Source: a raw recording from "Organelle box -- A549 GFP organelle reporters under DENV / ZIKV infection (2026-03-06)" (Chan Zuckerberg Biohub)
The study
Live A549 human lung adenocarcinoma cells, each well carrying one GFP-tagged organelle marker, were imaged every 6 h in four conditions: two uninfected replicate wells, a dengue-virus well and a Zika-virus well. With this marker there are 9 dengue fields (C2), 9 Zika fields (D2) and 16 uninfected fields (A2, B2).

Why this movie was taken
It is one field from dengue well C2, part of a collection for comparing organelles across conditions; it was not chosen for what it shows. Left, GFP-tagged TOMM70, marking the mitochondrial outer membrane: spinning-disk confocal, maximum projection that may not span the cells' whole depth, reduced in size, gamma 0.7, fixed contrast; the brightest parts can saturate. Right, label-free phase reconstructed from brightfield, one plane of the same field. Scale 0.353 µm per pixel. Only 4 frames, at 0, 6, 12 and 18 h after the first; filming began a few hours after virus was added, exact delay and dose not given. No channel reports which cells are infected. Cells can move, divide or detach unseen between frames. Bleaching, drift and focus are uncorrected. Fields of one well may overlap and are not independent replicates.

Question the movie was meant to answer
Do the mitochondrial network, cell shape or cell number change over 18 h in a dengue-exposed well, and does any change differ from uninfected or Zika wells?

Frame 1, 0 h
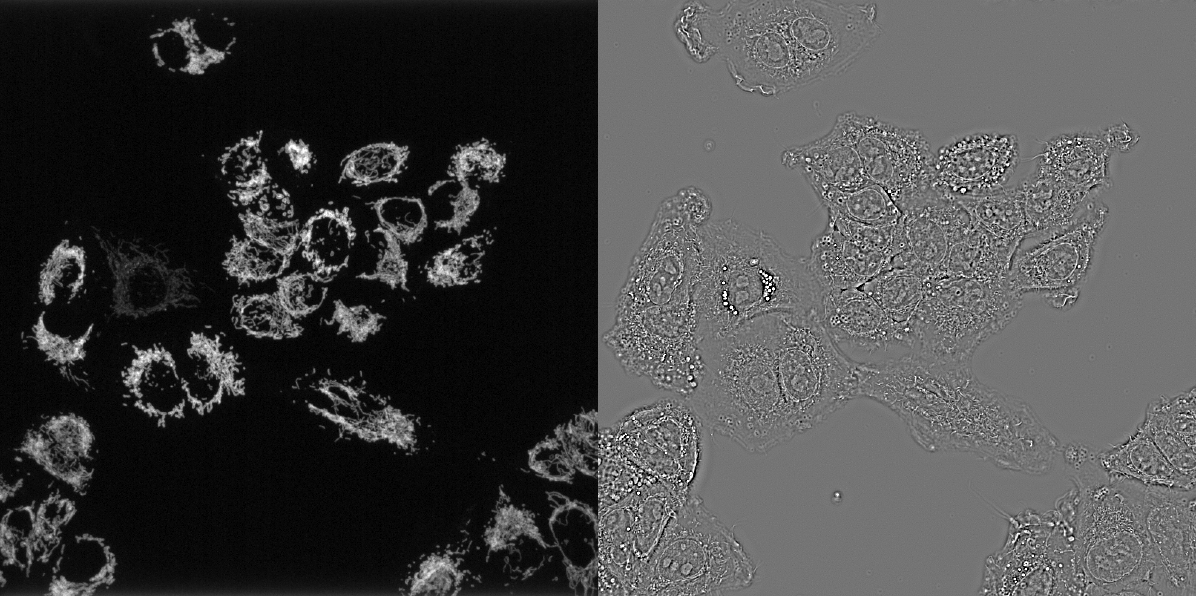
These are A549 lung epithelial cells growing in flat, adherent islands, each with a mitochondrial network that fusion and fission continually remodel while motors carry it along microtubules. TOMM70 sits in the outer membrane, where it receives chaperone-bound proteins for import; it also helps MAVS relay RNA-virus alarms, so the label marks a surface involved in both metabolism and innate immunity. Dengue replicates on remodelled ER membranes. In other work its NS4B protein elongated mitochondria by blocking DRP1-driven fission, whereas its protease cut mitofusins and favoured fragmentation, so either outcome is plausible here.

At this first time point, a few hours after virus was added, the cells look largely intact: they are spread, nucleated and in contact, with ruffled free edges and no widespread rounding. Their mitochondria cluster around the nuclei but differ between neighbours: some cells hold long, interwoven filaments, while others hold short rods and small rings, suggesting a different fission–fusion balance or mild stress. One cell with refractile granules beside its nucleus has a dim but filamentous network, probably because it expresses less tagged protein. None of this variety identifies infected cells, and it may simply be normal for this line; this frame is the baseline.

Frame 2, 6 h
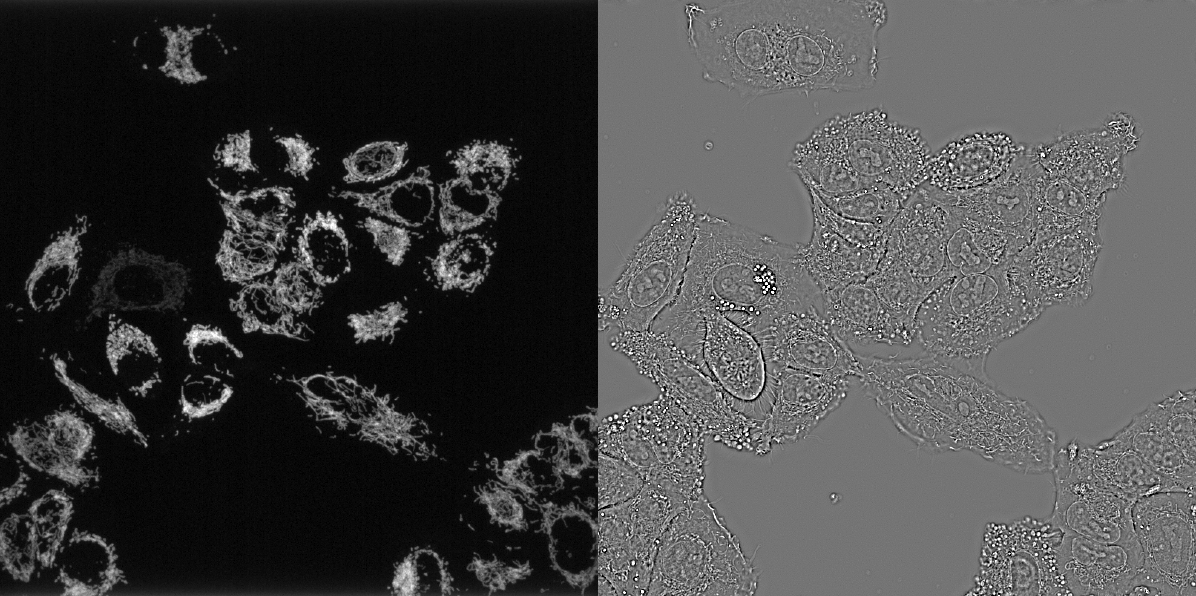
The epithelium keeps rearranging and dividing, with no sign of widespread death. Where two cells lay below the dim cell, there are now three. Two are small neighbours with mitochondria in crescents facing away from each other, as sister cells often look, so one cell probably divided unseen. In the neighbouring island, one large nucleus has likewise given way to two, pressed together with mitochondria on their outer sides: a second probable division. The third cell below the dim one has drawn up into a compact teardrop, leaving a fringe of thin retraction fibres. Its nuclear region looks coarse and thready, without the smooth envelope of its neighbours, so it may be entering mitosis, when cells release their adhesions and leave such fibres (PMC9106588). Interphase cells can also round up this way (PMC10165398). Beside it, a cell has stretched into a spindle, aligning its mitochondria lengthwise.

Network responses diverge: the long cell and parts of the central island show longer, clearer filaments, the teardrop cell holds mostly short rods, as mitotic fission would give, and the dim cell has drawn its peripheral filaments inward. In the binucleate cell, mitochondria and granules gather more tightly between the nuclei, probably through microtubule transport. Dengue could favour fusion in some cells, but ordinary shape change and cell-cycle dynamics suffice.

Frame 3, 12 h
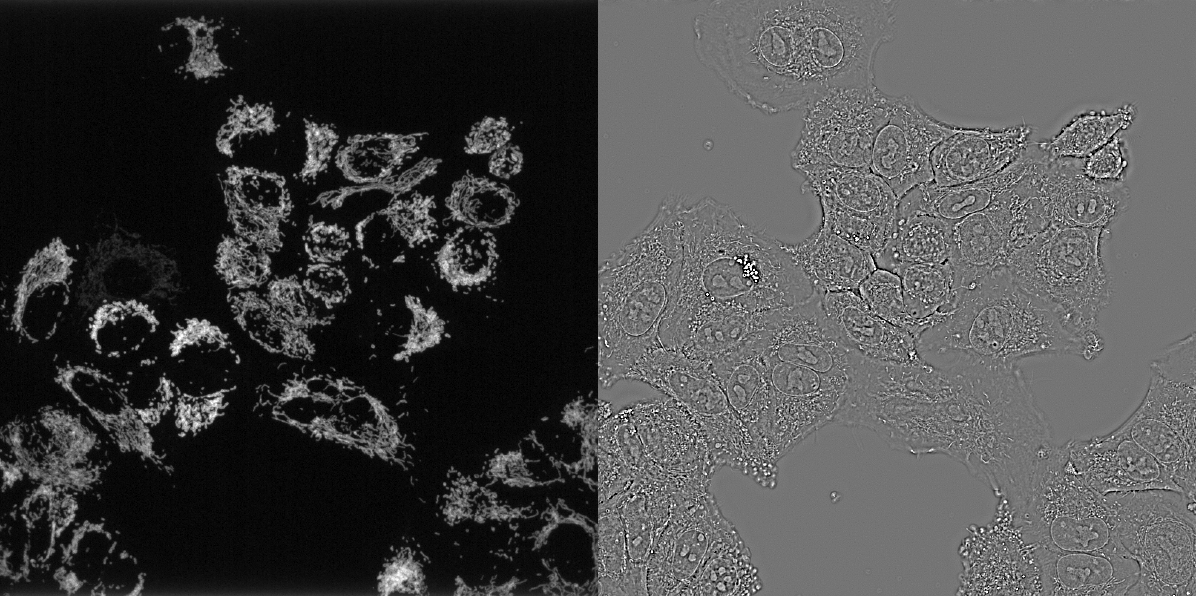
The epithelium keeps dividing, and the cells tolerate large shape changes. Where the teardrop cell stood there are now two flat cells with separate nuclei and mitochondria gathered on their far sides. The teardrop was therefore probably rounding for division, and its daughters have since re-spread, although a cell migrating in cannot be excluded. Where one cell carried a mitochondrial ring in the central island, two small rounded neighbours now each hold their own ring, so it probably divided too. At the island's far free edge, two compact, sharp-edged cells are likely another recent sister pair, still re-spreading. The island thus holds about 17 nuclei, up from about 15. All three pairs contain many short rods. In other cells CDK1-activated DRP1 splits mitochondria at mitosis (PMC10378656), which would explain this without infection.

The binucleate cell has spread a broad lamella and reached the island, keeping mitochondria between its nuclei. A granular island cell has spread and lost most of its conspicuous granules. Its neighbour has stretched, drawing its filaments into a parallel bundle, probably along microtubules, while the long cell has widened and its mitochondria have opened into a loop around clear areas.

Rods and filaments still coexist, without the uniform elongation or fragmentation that a clear dengue effect might produce.

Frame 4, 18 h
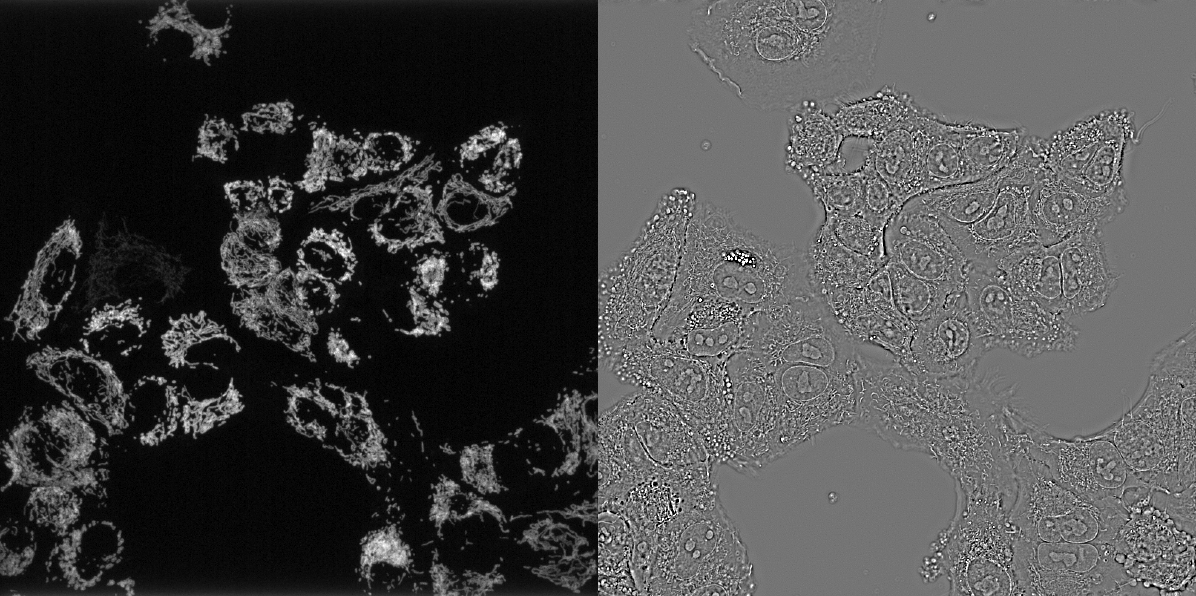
The epithelium divides faster than in the earlier intervals, and its mitochondria follow each cell's division and spreading rather than one common programme. The central island now holds about 22 nuclei, up from about 17, with five probable but unseen divisions. Near the free edge, a cell with a bright mitochondrial ring has given way to two with nuclei pressed together and short, clumped mitochondria on their outer sides. A crescent cell beside it seems to have become two, also with networks facing away. A small pair has appeared on the opposite side, the cell that lost its granules now has two smaller nuclei in its place, and one corner cell has become two compact granular cells, with a bare gap and retraction fibres where the sheet has opened. The earlier edge pair has flattened enough to show its nuclei, supporting the sister-cell reading.

The long cell has narrowed and its loop has condensed into a mesh, while sparse mitochondria lie between it and the neighbouring island. The former spindle cell has rounded out, its filaments now encircling the nucleus, whereas the stretched island cell keeps its parallel bundle. In the neighbouring island, a large flat cell has pulled up into a raised, granular, beaded body although its mitochondria remain filamentous; retraction, mitotic entry or early damage could each explain this. A few other cells hold conspicuous granules or dark vacuoles, perhaps lysosomes or lipid droplets.

Over 18 h, this field shows neither widespread death nor uniform fragmentation or elongation. Low infection or a late effect could explain that; only the other wells can test a subtler shift.

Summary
A549 cells form a growing, motile epithelium in which fission, fusion and microtubule transport continually reshape each cell's mitochondria. TOMM70 marks the outer membrane, so it reports network form and position, not respiration or infection. At 0 h, neighbouring cells already differed, some holding long filaments and others short rods or rings. By 6 h, probable sister pairs had formed below the dim cell and in a neighbouring island, and another cell had rounded into a teardrop with retraction fibres. By 12 h two cells stood in the teardrop's place, so it had probably divided; two more likely sister pairs had appeared in the central island and at its free edge, and one island cell had stretched its mitochondria into a parallel bundle. By 18 h five further probable divisions had crowded the island, the spindle cell had rounded out, the long cell's loop had condensed into a mesh, and one large flat cell elsewhere had pulled up into a granular body. Networks appear to follow division, stretching and spreading, although no cell was caught unambiguously in mitosis and identities across 6 h gaps are inferred.

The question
This movie answers the question partly. Cell number clearly rises: the central island goes from about 15 nuclei at 0 and 6 h to 17 at 12 h and 22 at 18 h, mostly by probable division. The area occupied by mitochondria in the field grows by about a third. Individual networks and shapes change in every interval, but rods and filaments coexist in all four frames, with no field-wide elongation, fragmentation, rounding or death. Mean traced segment length stays at 2.2–2.5 µm, a coarse measure that could miss a subtle shift. In three uninfected fields it was 2.3–2.4 µm and mitochondrial area grew by about 40–50%; one Zika field gave 2.2–2.3 µm and about 15%. These few fields suggest no large difference in network form and cannot test a difference in growth. Nothing here can be attributed to dengue: infected cells are unmarked, infection may be sparse, and baseline came after virus addition.

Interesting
1. The binucleate cell keeps most of its mitochondria between its nuclei throughout, about 83% of its TOMM70 signal at 0 h and over 90% from 6 h, even while spreading. Its nuclei may share one microtubule-organising region. The placement is clear, the cause a guess. Staining centrosomes and microtubules, then depolymerising microtubules with nocodazole, would test it.

2. Small, probable daughter cells often hold short rods, in crescents facing away from each other or in rings, though the pair below the dim cell also keeps some long filaments at 6 h and its upper cell shows branching tubules by 18 h. In other cells the network re-fuses by the end of cytokinesis (PMC10378656), so rods that persist here would suggest slower refusion during spreading. I am moderately confident of the pattern, less of the mechanism. Imaging every 5–10 minutes with a nuclear marker, with and without DRP1 inhibition, would test it.

3. Refractile granules change differently between cells: the dim cell's gather into a tight cluster by 12 h, a granular island cell looks much smoother by 12 h, and another cell beside the dim one is granular at 18 h. This could be lysosome or lipid-droplet turnover; dengue triggers lipophagy in other cells (PMC3185800). However, granule-rich cells that come and go also appear in an uninfected field, so no virus is needed, and focus may contribute. LipidTOX, LAMP1 and dengue NS3 staining across conditions would test a link.

